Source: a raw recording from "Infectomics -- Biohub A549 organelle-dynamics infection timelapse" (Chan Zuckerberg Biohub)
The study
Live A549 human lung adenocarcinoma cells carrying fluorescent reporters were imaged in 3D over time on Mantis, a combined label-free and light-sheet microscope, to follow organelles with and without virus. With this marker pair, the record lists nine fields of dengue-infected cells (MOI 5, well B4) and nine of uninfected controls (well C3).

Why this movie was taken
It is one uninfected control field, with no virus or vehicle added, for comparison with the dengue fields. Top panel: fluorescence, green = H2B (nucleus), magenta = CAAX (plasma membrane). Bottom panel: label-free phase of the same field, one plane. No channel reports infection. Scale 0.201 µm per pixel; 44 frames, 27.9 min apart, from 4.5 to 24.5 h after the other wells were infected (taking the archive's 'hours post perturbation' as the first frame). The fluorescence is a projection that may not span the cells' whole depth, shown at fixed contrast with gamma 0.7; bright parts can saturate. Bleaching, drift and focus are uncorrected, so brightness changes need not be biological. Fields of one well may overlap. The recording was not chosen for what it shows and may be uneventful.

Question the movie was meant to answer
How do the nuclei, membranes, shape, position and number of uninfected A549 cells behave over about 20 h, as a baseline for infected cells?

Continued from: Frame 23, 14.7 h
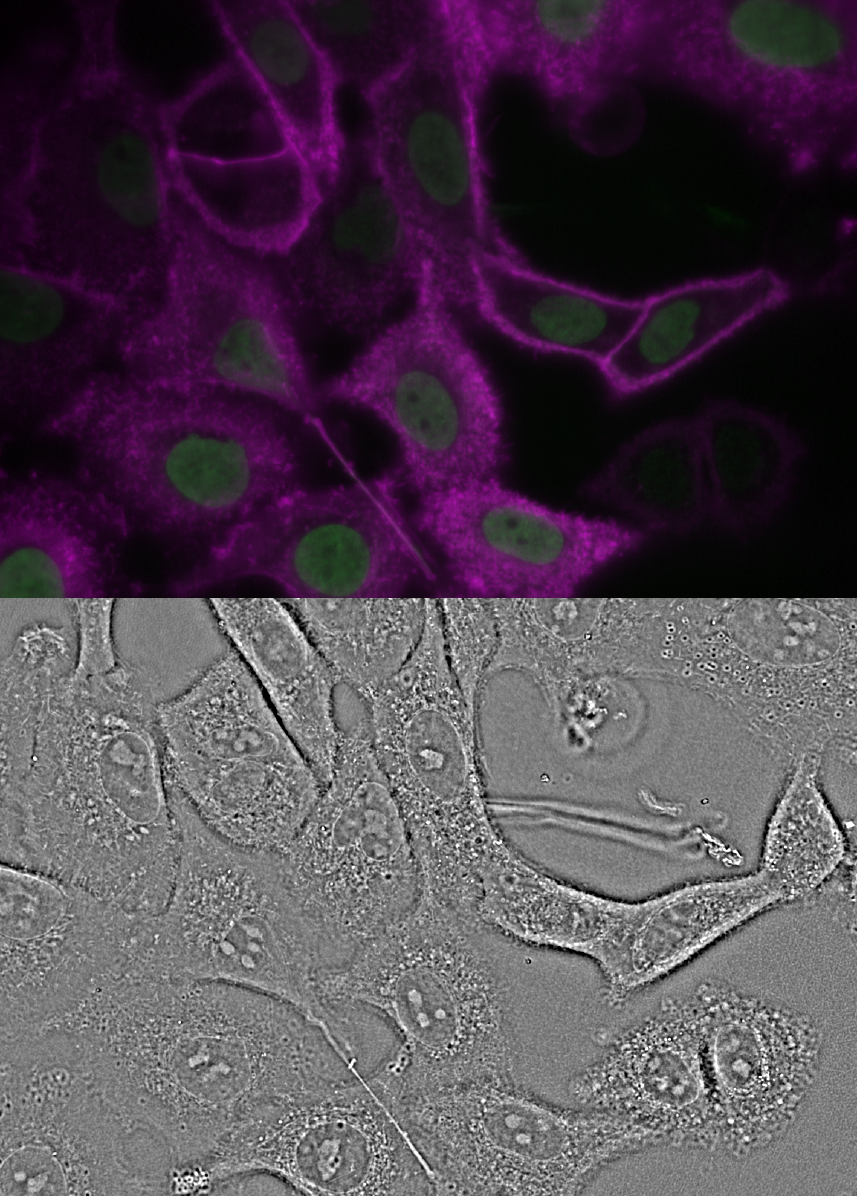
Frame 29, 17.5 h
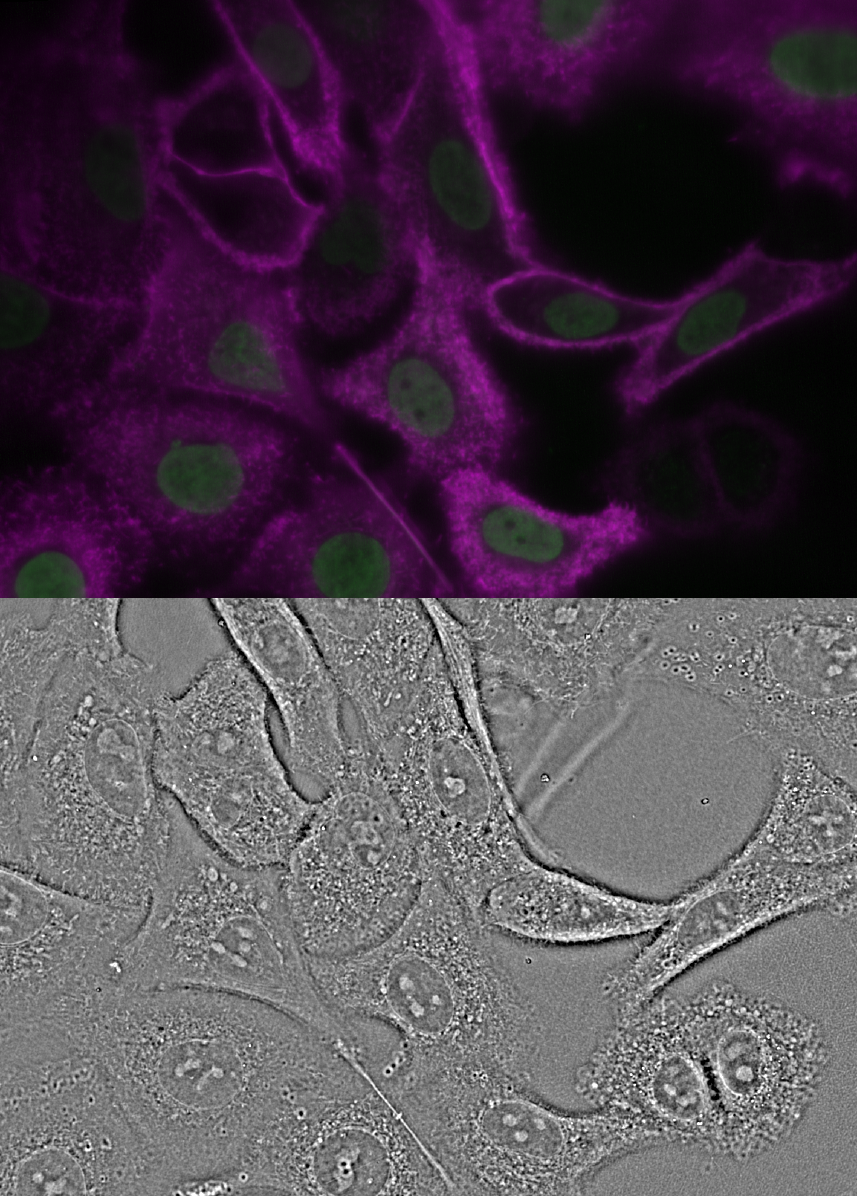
The patch stays in interphase, and its main activity is remodelling cell contacts by traction and retraction. The triangular cell's inner daughter pulls its trailing end off the tall neighbour into a smooth, CAAX-rich curve by 16.1 h, then narrows to a spindle. Its sibling elongates along the cell across the gap, so their broad shared boundary shrinks toward a pointed contact. Loss of rear adhesions with actomyosin contraction probably drives this, weakening an epithelial-like junction without breaking it. From about 16 h a slender CAAX-rich process from a cell above thickens and lengthens down the tall cell's free edge, gaining roughly 10 µm in an hour and a half and nearing the spindle daughter by 17.5 h.

The cell across the gap flattens and shows nucleoli, fitting post-mitotic respreading, though I cannot confirm its division. The H2B-poor pair's edge turns concave as a gap opens beside the elongated neighbour.

The first pair's taut strand and bead persist about 12 h after furrowing, with a thin H2B line along much of its length and the upper nucleus still tapered. A chromatin bridge that outlasts ordinary abscission by this much fits a cut held back by trapped chromatin, though abscission itself is not reported here.

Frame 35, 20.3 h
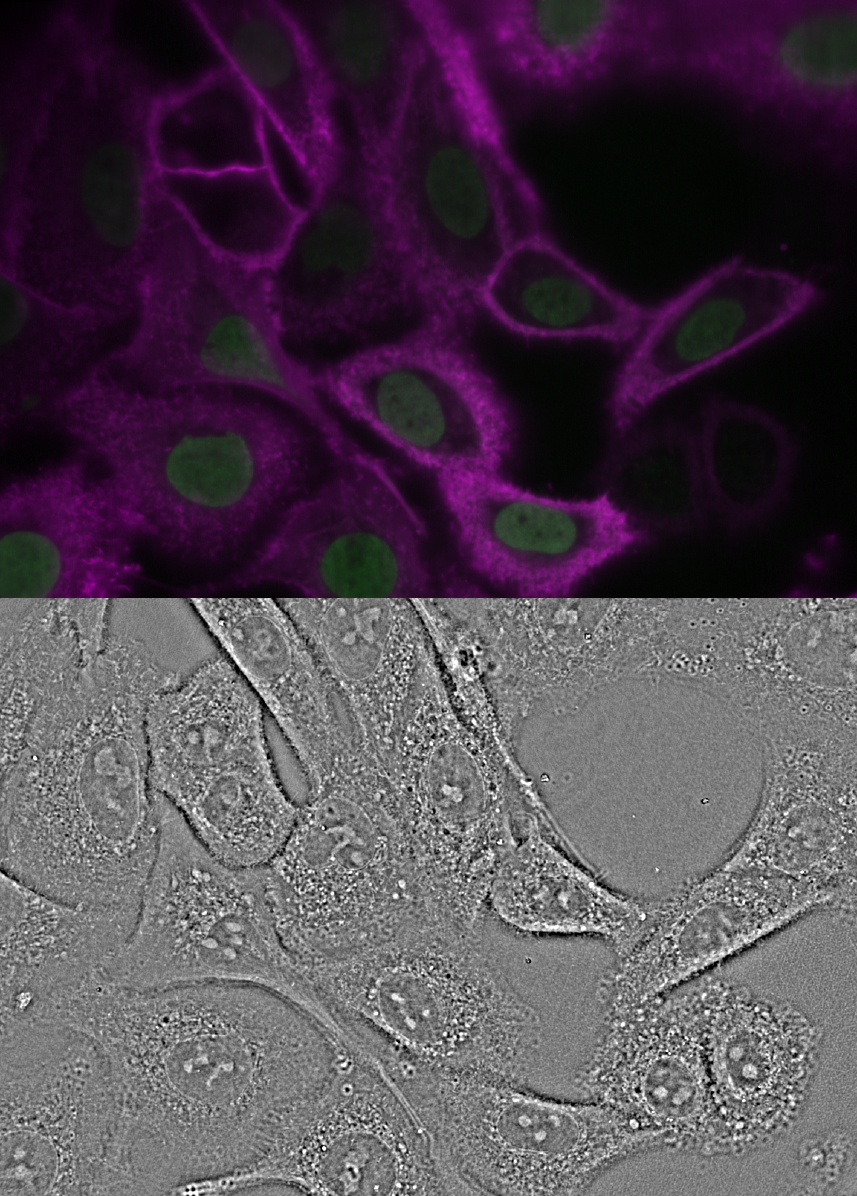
No cell divides here; the interphase patch keeps reshaping, and the main change is in the first pair's long tether. Between 18.0 and 18.5 h the straight CAAX strand becomes kinked and irregular. It then shortens and fades at its far end while a broader process from the upper daughter runs along its near part. This suggests tension has eased, through the lower daughter's return, detachment or severing out of view. Phase still shows a bead and a continuous line, so a break is unproven. H2B in the strand grows patchy and faint as it kinks, but the upper nucleus keeps a long H2B tail into the process, so chromatin is probably still drawn out and slackening has not freed it.

The star-shaped cell beside the tether withdraws its upper arm, becoming oval and abutting the cell below. The spindle daughter shortens into a compact triangle, yet keeps a pointed contact with its sibling, whose arm across the gap has pulled back. The neighbouring process reaches the triangle's free edge by 18.0 h, broadens there, then begins to draw back by 20.3 h, leaving a thin beaded strand.

The presumed corpse drifts under the process and the cells above, and its CAAX-marked sphere is gone by 18.5 h. A smaller refractile remnant stays against these cells, fitting break-up or uptake, though neither is proven.

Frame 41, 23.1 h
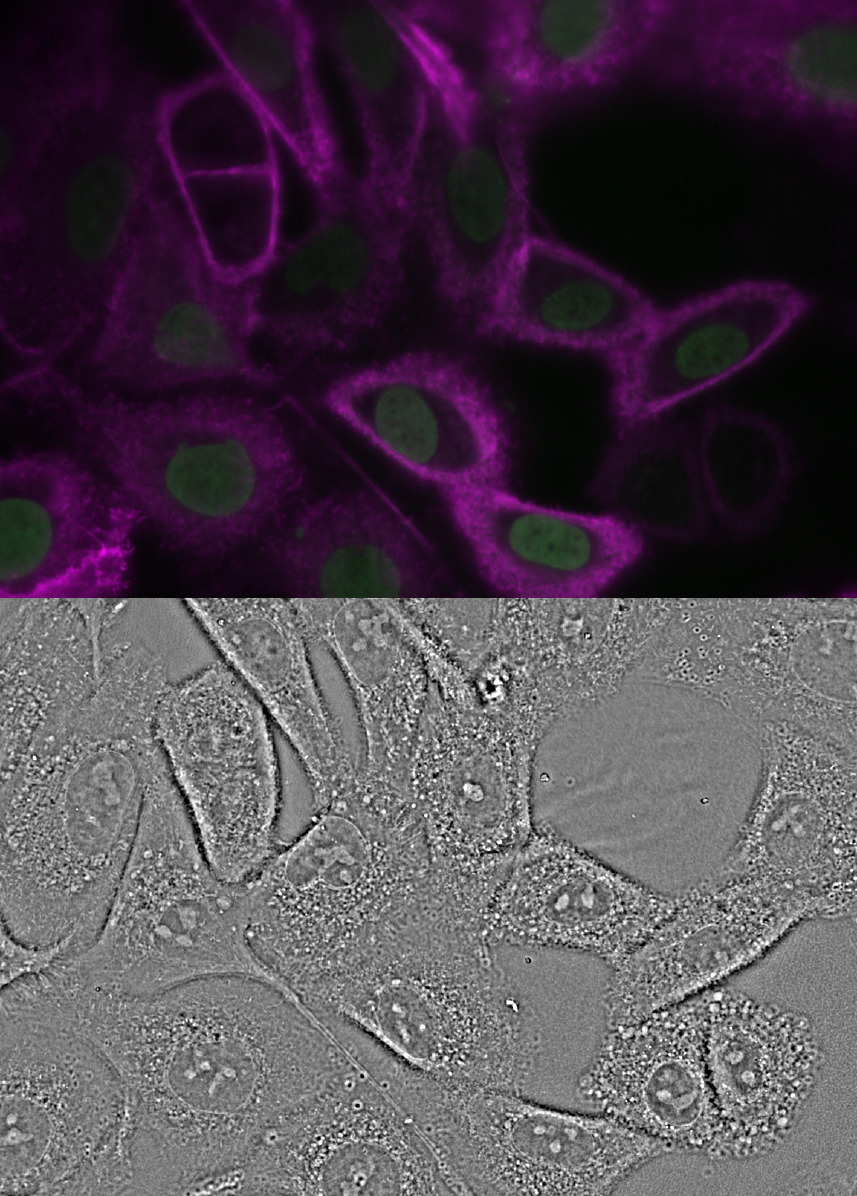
No cell divides in this interval; the interphase patch consolidates by withdrawing long processes and broadening neighbour contacts. The slender process along the tall cell's free edge, already drawing back, is a thin taut strand at 20.8-21.2 h; by 21.7 h its end has snapped up into a bulb, and by 22.2 h that is absorbed. Its CAAX-rich end bunches up as it does so, while a fine thread remains toward the triangular daughter, probably a retraction fibre. Lost tip adhesion with actomyosin contraction would explain this. The triangular daughter spreads and replaces its pointed sibling contact with a broader one.

The H2B-poor pair pulls in its side lobes by about 22.6 h, becoming a smooth capsule with a straight shared boundary. This suggests weaker lateral adhesion and higher cortical tension, and neither cell rounds for mitosis.

The first pair's upper daughter withdraws its broad process, and the strand straightens again, so it is probably back under tension. A thin H2B line is again visible along it at 22.2-23.1 h, and the upper nucleus still trails a pointed tail at 22.2 h, looking blunter by 23.1 h. The probable chromatin bridge has therefore lasted more than 17 h after furrowing. A CAAX-rich ruffled edge grows on the cell at the lower left margin, probably active protrusion.

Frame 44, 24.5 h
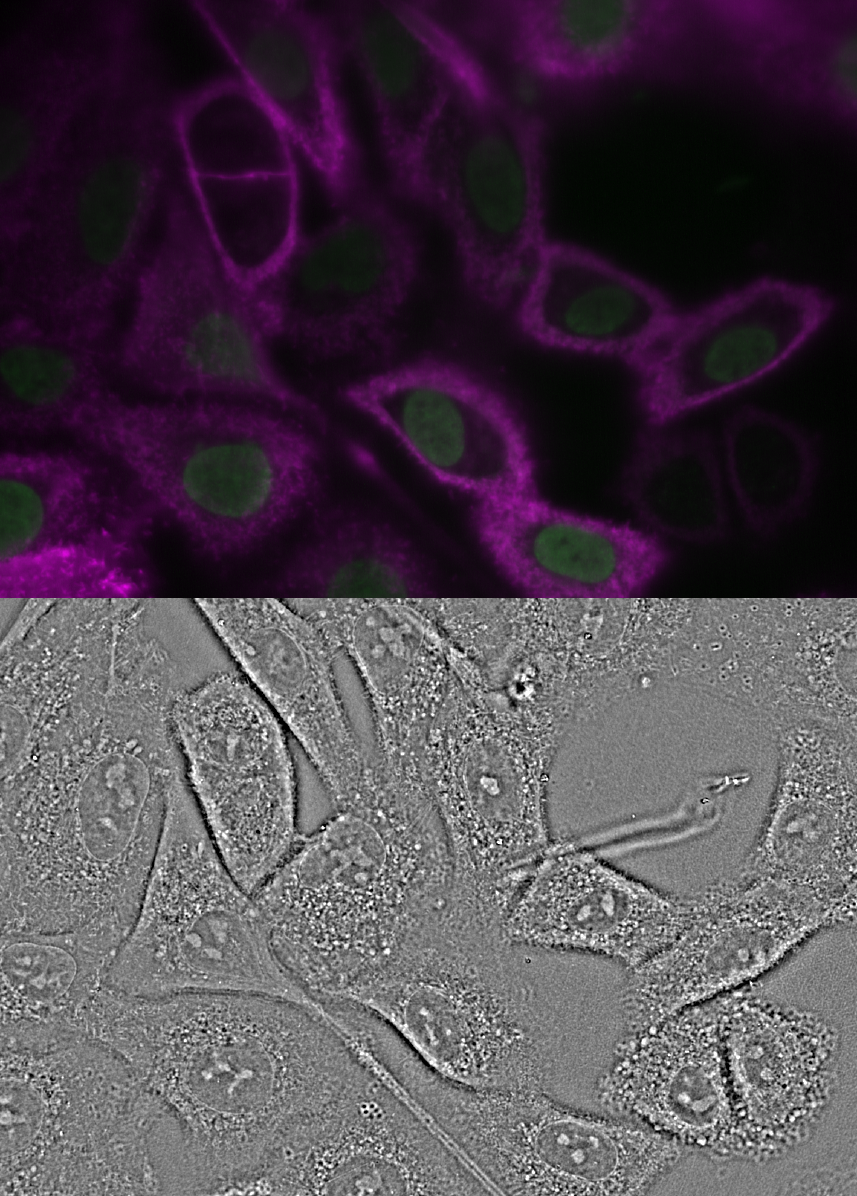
The upper daughter of the first pair is sending its process back out along the old tether, with no division anywhere in the patch. CAAX bulges appear along the strand by 24.0 h, and by 24.5 h phase shows a thicker, double-edged process running out to the field edge. The H2B line visible along the strand at 23.1 h can no longer be traced at 24.0-24.5 h. The bridge may have broken, or the strand may simply have left the projected depth; the upper nucleus keeps a short point, so its shape does not decide between them.

A nucleus comes back in at the left margin, only partly explained by field drift; it is probably the neighbour that had crawled out there some hours earlier. The H2B-poor pair stays a smooth capsule. The rod crossing the gap is probably a settled fibre, not a protrusion.

As a baseline, I count four divisions and a probable fifth, all by 14.7 h, with continual remodelling afterwards. No cell clearly died during the recording; the corpse present at the start is now only a compact refractile remnant among the cells above the gap.

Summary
These uninfected A549 cells form a loose epithelial patch that keeps growing and rearranging. Cells crawl by extending membrane and pulling against substrate adhesions, and divide by rounding up, splitting and respreading. At 4.5 h no cell is clearly mitotic. The central cell has condensed chromosomes by 5.0 h and two chromatin masses a frame later. An H2B-poor cell rounds by 6.4 h and is two cells by 6.8 h. The triangular cell rounds at 7.8 h and has divided by 8.2 h. The solitary cell is in prophase at 11.9 h, shows a probable metaphase plate at 12.4 h and is two cells by 12.9 h. A cell across the gap probably divides by 14.7 h. Rounded cells are about 18-24 µm across. CAAX-rich retraction fibres hold much of the mother's footprint, and daughters respread partly along them. After 14.7 h I see no division here. Cells withdraw processes, broaden some contacts and loosen others, yet the patch stays connected. The first pair stay joined by a probable chromatin bridge: an H2B thread links the nuclei from about 7 h, runs in the long tether at 13-18 h, turns patchy as the tether slackens near 18.5 h, is seen again to 23.1 h and is lost by 24.0 h. The corpse present at the start loses its spherical outline by 18.5 h and ends as a small remnant among neighbours.

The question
Partly answered. Interphase nuclei stay mostly oval with nucleoli, while a few are lobed, budded or drawn out. Membranes constantly protrude, retract and exchange contacts (9.2–24.5 h). Four divisions and a probable fifth (5.0–14.7 h) add cells, and no new death is clear. Net number is uncertain because cells cross the field edges, one leaving at the left margin and probably returning, and H2B counts miss the dim pair. Field H2B signal falls to under a fifth by about 12 h, then levels off. Three other control fields of this well dim along the same course, so bleaching is the likely cause and intensity makes a poor baseline. One control field cannot give rates or variability, and without the dengue fields it shows no viral effect.

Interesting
1. The first pair stay tethered for over 17 h after furrowing, with an H2B thread in the tether, a pointed upper nucleus and a phase-dense bead. The thread carries more H2B relative to CAAX than nearly all other membrane edges, so a chromatin bridge is well supported, and in other cells such bridges delay abscission for hours [PMC8699595]. Whether abscission was really pending, and whether the bridge finally broke, is not shown. Imaging LAP2β or BAF, a midbody marker and tubulin would help.

2. All divisions in this field fall in the first half, but this is probably chance. Other control fields of the same well, imaged and bleached alike, show cells dividing at about 15.5 h and 24 h, so light dose or crowding has not stopped the cycle. A slower cycle remains possible; counts over all nine fields and a FUCCI reporter would test it.

3. Many cells look more granular in phase late than early. Fine phase contrast rises by roughly 15-40% in this and three other control fields, so it is shared across the well; a fall in short CAAX projections is not supported by a comparable measure. Lysosome or lipid-droplet build-up, from stress or ageing medium, is possible; a slow focus shift could also do it. Confidence is low. Full phase stacks, LysoTracker or BODIPY staining and unilluminated controls would test it.

